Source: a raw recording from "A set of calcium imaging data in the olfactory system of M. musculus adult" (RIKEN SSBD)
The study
In vivo two-photon GCaMP imaging of the adult mouse olfactory system, from sensory neurons to mitral/tufted cells, comparing activity during nasal airflow (natural breathing, artificial sniffing or continuous flow) and during odors at several dilutions.

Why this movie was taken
It is one trial of a series with guaiacol or acetophenone under periodic or continuous airflow. Here the label indicates guaiacol 1:1000 with continuous airflow instead of sniff pulses; the odor itself may be pulsed. The signal is inferred to come from mitral/tufted cell dendrites in glomeruli; the GCaMP variant is not recorded. Both panels show the same 509 x 24 µm strip (0.66 µm per pixel, enlarged 3x). Top: fluorescence in gray, lightly smoothed. Bottom: dF/F against the mean of 47-52 s, 4 µm blur: black no change, red +30%, yellow +80%, white +150% or more, blue -25%, cyan -50%. 207 frames, 0.106 s apart, each the mean of 3 scans, cover 47.0-68.8 s of a 76 s recording. Odor onset, about 54 s, is inferred from sampled trials, not recorded. No motion or bleaching correction; detector offset not subtracted.

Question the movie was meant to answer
Does fluorescence along the strip change around odor delivery under continuous airflow and, if so, where, when and in which direction?

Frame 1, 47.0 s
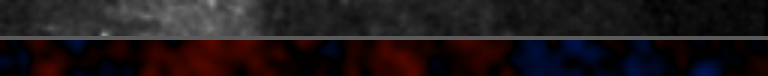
Mitral and tufted cells, the output neurons of the olfactory bulb, are probably what we are watching, through the apical dendrites they send into glomeruli. In mice, sensory neurons expressing the same odorant receptor converge on a glomerulus and release glutamate onto these tufts, while local interneurons inhibit them and the sensory terminals. GCaMP brightens as dendritic calcium rises, so guaiacol could raise the signal where its receptors feed in, or lower it where inhibition cuts ongoing activity. Sensory neurons also respond to airflow itself, and sniffing normally packages their input into bursts. Continuous flow removes that imposed rhythm, so the trial asks what odor does against steady mechanical drive.

The system is now before the inferred odor onset. One stretch about 100 µm wide has the highest resting fluorescence, plausibly one or two glomerular tufts, though expression level or focal depth could also make it bright. Calcium signal there and in a neighboring patch sits slightly above the baseline mean, while patches in the dim far half sit slightly below. These departures are weak, and this frame belongs to the baseline window, so they may be spontaneous dendritic activity, small tissue movement or photon noise; one frame cannot separate them.

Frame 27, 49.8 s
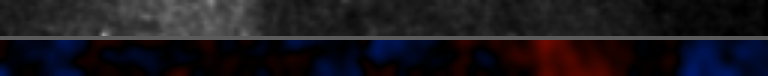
The tufts show no lasting change before odor; their calcium signal flickers around baseline, one stretch at a time. The middle stretch swings most: it falls to about 8% below its mean at 48.0-48.3 s, jumps to about 10% above it at 48.6 s, and is near baseline again by 49.3 s. The brightest stretch dips by about 8% at 48.0 s, is about 5% above baseline by 48.3 s, and has settled by 49.8 s, when a stretch farther along the dim half is raised by about 6%.

The complete stretches are about 90-115 µm wide, the size of mouse glomeruli and far wider than the blur, and each rises and falls as a block while its neighbor does something else. Photon noise alone, which I left open earlier, is therefore unlikely, and a slight focal shift should move adjacent stretches together. Probably the dendrites of one glomerulus share spontaneous or airflow-driven input; in awake mice, basal glomerular activity comes partly from sensory neurons firing on their own or under airflow [PMC13116878]. An odor response must outlast or exceed this flicker.

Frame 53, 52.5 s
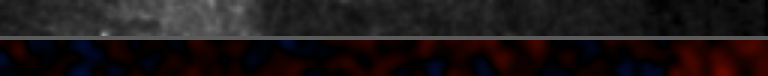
The tufts are still in their pre-odor state, and nothing in this interval lasts or builds. The raised stretch in the dim half at 49.8 s is back at baseline by 50.2 s and a little below its mean at 51.0 s. The middle stretch is raised by up to 8% near 50.2 s, weaker at 50.7 s and about 7% below its mean by 52.1 s. The slight rise at the dim far end at 52.5 s is comparable.

These swings strengthen my reading of glomeruli fluctuating as units. Signals about 25 µm apart follow each other closely inside a stretch (correlation about 0.8) but hardly at all across a border (about 0.1), as expected if dendrites in one glomerulus share input and neighboring glomeruli do not. Movement common to the whole strip would not respect those borders, and lateral shift stays well under 1 µm. Rises and drops are about equally common, so the baseline itself probably includes ongoing activity. Steady airflow evokes no visible sustained or regularly repeating response; with periodic airflow, in a companion trial, the brightest stretch swings by about 30% either way with every 0.6-s sniff.

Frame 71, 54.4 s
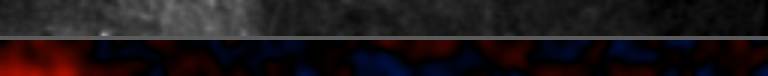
The first candidate odor response appears: between 54.3 and 54.4 s, calcium signal rises to about 11% above baseline on average, and up to about 20% along one edge, across some 50 µm at the end of the strip beyond the brightest stretch. This rise is larger and more uniform than the flicker around it, and it comes just after the inferred odor onset. The tissue is dim at rest, and the neighboring brightest stretch is back near baseline without rising. That is what guaiacol-sensitive sensory axons beginning to excite one glomerulus's mitral/tufted dendrites would look like, with the strip's end cutting the glomerulus off. A single small sample cannot exclude spontaneous flicker or a brief focal shift; persistence would.

Elsewhere the cells show only weak changes. The far-end rise lasts until about 53.1 s and reverses by 53.8 s. The brightest stretch sits about 1-7% low from 53.5 to 54.3 s, longer than earlier dips, but this begins before the inferred onset and other stretches dip too, so odor-driven inhibition is unlikely.

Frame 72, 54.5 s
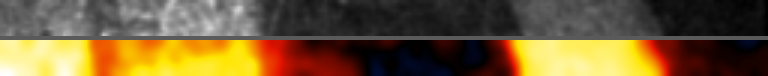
Three groups of mitral/tufted dendrites become active almost together, and this is very probably the odor response. Within about 0.1 s, calcium signal climbs past +100% in the end patch that began rising at 54.4 s, to about +60-90% across the brightest stretch, and to about +110% in a roughly 90 µm domain in the dim half. That domain did not stand out in resting brightness, though its signal had already flickered as one block; it now shows sharp borders, while the middle stretch beside it stays near baseline.

A focal shift, which I left open at 54.4 s, would not easily produce such selective, glomerulus-sized steps. Guaiacol probably drives sensory axons into at least three glomeruli, with a less raised seam separating the end patch from its bright neighbor. The end patch leads by about 0.1 s, perhaps because its input is stronger or more sensitive. A pressure step as the odor valve switches could also contribute. Inhibition is not evident.

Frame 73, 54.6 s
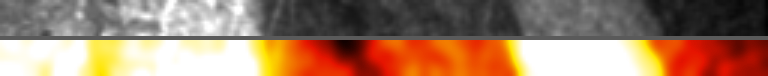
The odor response is still building steeply, and its footprint is widening. In the end patch, most of the brightest stretch and the dim-half domain, mitral/tufted calcium signal now reaches +150% or more, the top of the scale, so their peaks can no longer be ranked. Their borders have not moved, which argues further against a focal shift. The seam beside the end patch has risen too but still lags.

New in this frame, tissue near baseline 0.1 s ago rises to roughly +30-60% between the brightest stretch and the dim-half domain, and about +20-35% at the far end. Guaiacol may be recruiting more weakly driven glomeruli slightly later, or dendrites passing between them. Out-of-focus light from the strongly active tufts could also contribute, since little is needed to raise dF/F in dim tissue. A narrow gap staying near baseline shows the rise is not uniform, though that does not settle which explanation holds. No tissue shows a clear drop, so inhibition remains undetected.

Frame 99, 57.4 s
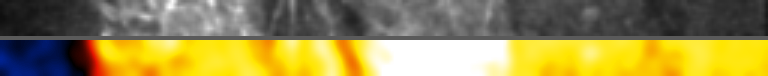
The responding glomeruli now follow a shared beat of about 0.6 s, yet each handles it differently. Mitral/tufted calcium in the brightest stretch and dim-half domain peaks at 54.7, 55.3, 55.9, 56.5 and 57.1 s, near or above the scale's top, and between peaks falls to about +55-80% and +70-95%. The far end follows the same beat about 0.1 s later, between about +50% and +120%. Guaiacol is probably arriving in regular pulses. Nothing beat before the odor, so breathing or airflow alone fits poorly, and a second guaiacol trial repeats the rhythm at nearly the same phase, as a controlled stimulus would.

The end patch, first to respond, shows only small steps as it falls from about +145% at 54.6 s to baseline by 56.5 s, then about 7-10% below it, while its neighbor stays high across a fixed border. Adapting sensory input or delayed inhibition by local interneurons could silence it while odor continues.

The middle stretch does the reverse: its troughs fill in from about +55% at 55.2 s to +140% by 57.0 s, so calcium from successive pulses sums into a plateau near the scale's top. That slow climb rules out stray light, suggested earlier, as its main source; it is probably another glomerulus with slower, sustained drive.

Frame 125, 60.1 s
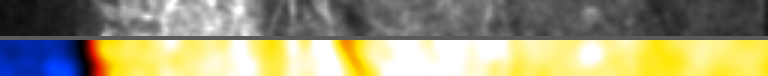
The 0.6-s beat continues for five more cycles, and the glomeruli now split into pulsing, sustained and suppressed groups. Mitral/tufted calcium in the brightest stretch and dim-half domain peaks at about 57.7, 58.3, 58.9, 59.5 and 60.1 s. In the brightest stretch the peaks shrink from about +145% to +120% and the troughs from about +57% to +40%; the dim-half domain declines in the same way. This is probably adaptation of sensory input or growing inhibition. The far end keeps nearly constant pulses, about +115% over +50%, each arriving about 0.1 s after its neighbors, so one shared movement or illumination change cannot explain them; its dendrites probably receive slower input that adapts less.

The glomerulus-sized domain between them stays near the scale's top, where only small ripples remain visible. A round body about 9-10 µm across in the dim-half domain falls less between pulses than its surroundings, perhaps a juxtaglomerular cell body with slower calcium clearance.

The end patch deepens to about 15-20% below baseline and barely follows the pulses. Inhibition, desensitized sensory neurons or loss of tonic, airflow-driven input are possible; bleaching alone fits poorly beside such active neighbors.

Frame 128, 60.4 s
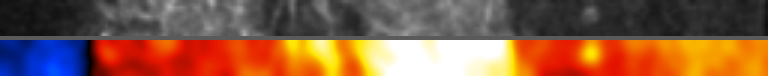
The mitral/tufted dendrites of the brightest stretch and the dim-half domain lose calcium together after their tenth peak, falling within about 0.3 s from roughly +120% to +30-40%. The fall is as steep as after each earlier pulse, so it is probably the ordinary emptying of calcium between odor pulses rather than a new inhibitory event. It already goes slightly lower than the previous troughs, which could be continuing adaptation or the first sign that the next pulse is not coming. The far end follows about 0.1 s later, as in every cycle, still about +90% at 60.3 s.

The middle domain stays near the scale's top, and its saturated area even spreads at 60.2-60.3 s, its usual late ripple, so a shared dimming is ruled out. Its calcium entry is probably self-sustained or supplied by longer-lasting input. The round body falls too, but proportionally less than its surroundings, fitting slower clearance in a cell body. The end patch remains suppressed by about 15-20%, showing no rebound as its neighbors quiet.

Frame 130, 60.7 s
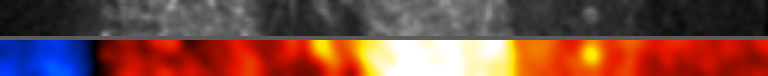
The rhythm of mitral/tufted calcium breaks here. The brightest stretch reaches about +10% and the dim-half domain about +27% at 60.55 s, the deepest troughs since the response began and later than the 0.6-s beat predicted. By 60.65 s, when the next peak would be nearly due, the brightest stretch has regained only about 13% and the dim-half domain about 19%, its round body brightening with it. These gains exceed the pre-odor flicker of about 3%, so excitation is returning, but late.

The far end and the strands beside the middle domain do not turn upward; the far end falls from about +60% to +25%. Its lag in earlier cycles was only about 0.1 s, so it has probably lost its input. The odor pulses have therefore probably ended, and the new rise in two glomeruli may be a rebound from inhibition, a last weaker pulse or residual odor; one or two frames cannot decide.

The middle domain remains near the scale's top. Beside it, one strand-like process stays high while its neighbor fades, probably dendrites belonging to differently driven cells. The end patch stays suppressed.

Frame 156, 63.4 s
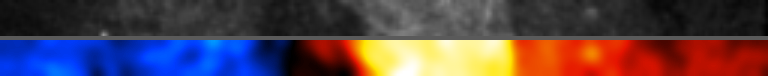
The mitral/tufted dendrites of the brightest stretch pass from excitation into suppression. Their calcium signal first rises once more, to about +70% at 60.9 s, then crosses baseline near 61.9 s and reaches roughly 25% below it by 63.4 s, joining the end patch. A small bright speck at its edge persists as the tuft dims, arguing against a large focal shift. Probably inhibition now outweighs excitation, or tonic sensory drive has fallen. Either would mean that some of this tuft's resting fluorescence reflected ongoing activity rather than expression or depth alone.

The dim-half domain shares that last rise, peaking near +93% at 61.0 s, then declines to about +40% without another cycle; its round body fades too. The rise comes about 0.2-0.3 s later than the beat predicted and is absent at the far end, which settles at about +10-20%. It is therefore more likely a rebound or residual input in particular glomeruli than an eleventh full odor pulse, and the pulses probably ended just after 60 s. The middle domain leaves the scale's top over most of its width, declining slowly to about +115-130%, as calcium entry outlasts that of its neighbors.

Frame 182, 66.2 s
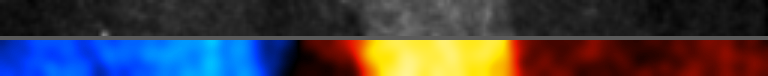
The mitral/tufted dendrites are now settling into three states: recovered, persistently excited and increasingly suppressed. The dim-half domain completes its return, falling from about +40% to about +10%. The largest step is between 64.9 and 65.2 s, and the slight lift just before is no larger than flicker. The 0.6-s beat has not returned anywhere, which supports odor offset just after 60 s. The round body fades too, still slightly above its surroundings. The far end changes little, staying about +10-20%.

The middle domain slips merely to about +90-100%, with fixed borders. GCaMP typically decays within a few seconds at most, so indicator kinetics alone cannot explain this; persistent firing or lingering odor input probably keeps calcium entering.

Meanwhile, suppression in the brightest stretch deepens to about 35%, and the seam beside the end patch sinks to the end patch's level of about 25%. Bleaching may contribute, but it should not give each stretch its own timing, and in a companion acetophenone trial the brightest stretch dips less and is back at baseline by this time. Prolonged inhibition or reduced tonic sensory drive fits better; the movie cannot separate them.

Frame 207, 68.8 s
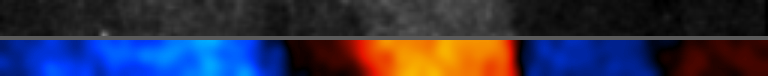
The mitral/tufted dendrites of the dim-half domain now pass from excitation into suppression, the third responding group to do so. Their calcium signal crosses baseline near 67.0 s and reaches about 10-15% below it by 68.8 s, with a sharp border against the far end, which stays slightly above baseline.

The brightest stretch holds its suppression at about 33-36%, and the end patch eases only from about 25% to 20%. Strongly excited tufts thus fall below baseline one after another, probably through lasting inhibition or adapted sensory neurons giving less tonic, airflow-driven input. With periodic airflow, in a companion trial, guaiacol nearly abolishes these two stretches' response to each sniff for several seconds, which fits a loss of airflow-driven signal. In other work, suppressed calcium in mitral/tufted cells nearly always came with reduced glutamate onto them [PMC8059884].

The middle domain declines a little faster, from about +90% near 66.5 s to about +60%, as its lingering drive weakens. Overall, under continuous airflow the strip shows rapid, glomerulus-sized excitation just after inferred odor onset, about six seconds of regular 0.6-s pulses, then diverging decay and delayed suppression; whether guaiacol alone causes this needs an odor-free trial.

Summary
Mitral and tufted cells probably supply this signal, through dendrites that receive sensory input in glomeruli; local interneurons can inhibit both partners. From 47 to 54 s their calcium only flickered, glomerulus by glomerulus, so steady airflow evoked no visible sustained or rhythmic response. At 54.4 s the end patch began to rise, and by 54.5-54.6 s it, the brightest stretch and a dim-half domain had climbed to the scale's top within fixed, glomerulus-sized borders.

Most of the strip then pulsed every 0.6 s for ten cycles, from 54.7 to 60.1 s, very probably following odor pulses. The end patch dropped out, reaching baseline by 56.5 s and then falling below it. The middle domain summed the pulses into a plateau near the scale's top, left it slowly after 61 s and was still about +60% at 68.8 s. The far end pulsed about 0.1 s late. After the last trough at 60.55 s, the brightest stretch and dim-half domain rose once more, to about +70% and +93%, then dropped below baseline near 62 s and 67 s. Pulsed excitation followed by delayed inhibition or reduced tonic sensory drive would explain most of this, but neither was measured.

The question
Yes: fluorescence changes strongly, first upward and then in both directions. The rise begins in the end patch at 54.4 s, reaches most of the strip by 54.6 s, and beats at 0.6 s until just after 60 s. Suppression appears in the end patch from about 56.5 s (57.4 and 60.7 s), the brightest stretch from 62 s and the dim-half domain from 67 s (68.8 s).

The movie answers where, when and in which direction clearly, but cause only partly. A second guaiacol trial repeats the pattern, and acetophenone gives a different one, so it depends on the odor. Odor onset and offset are still inferred, and there is no odor-free trial. Late dips could include some bleaching or drift, though under acetophenone the brightest stretch returns to baseline. Peaks are clipped by the scale, and the unsubtracted offset makes amplitudes approximate.

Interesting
1. Three strongly excited domains fall below baseline one after another, by about 10-35%. This could be lasting inhibition, or adapted sensory neurons giving less airflow-driven input. With periodic airflow, guaiacol nearly abolishes the sniff-locked signal of the end patch and brightest stretch for several seconds, which fits lost airflow drive, and elsewhere such suppression usually came with reduced glutamate [PMC8059884]. I am confident of the undershoot, not its cause. Test: odor-free and airflow-off trials, sensory-axon imaging, and local GABA receptor blockade.

2. One domain stays excited at least 8 s after the last odor pulse. Its persistence is clear and recurs in the companion trials, with either odor; recurrent dendritic excitation, lingering odor and persistent sensory firing are all possible. Test: record odor concentration with a photoionization detector and image sensory axons and mitral/tufted dendrites together, varying odor duration.

3. Several domains pulse every 0.6 s although airflow is labelled continuous, the same period as the artificial sniffs of the periodic trials. The beat is absent before and after the odor response and keeps nearly the same phase in a second trial, so pulsed odor is much likelier than free breathing; a small pressure pulse from the valve remains possible. Glomeruli treat the same pulses as adapting, faithful or summing signals. Test: valve and respiration records, blank pulses and constant odor over repeated trials.

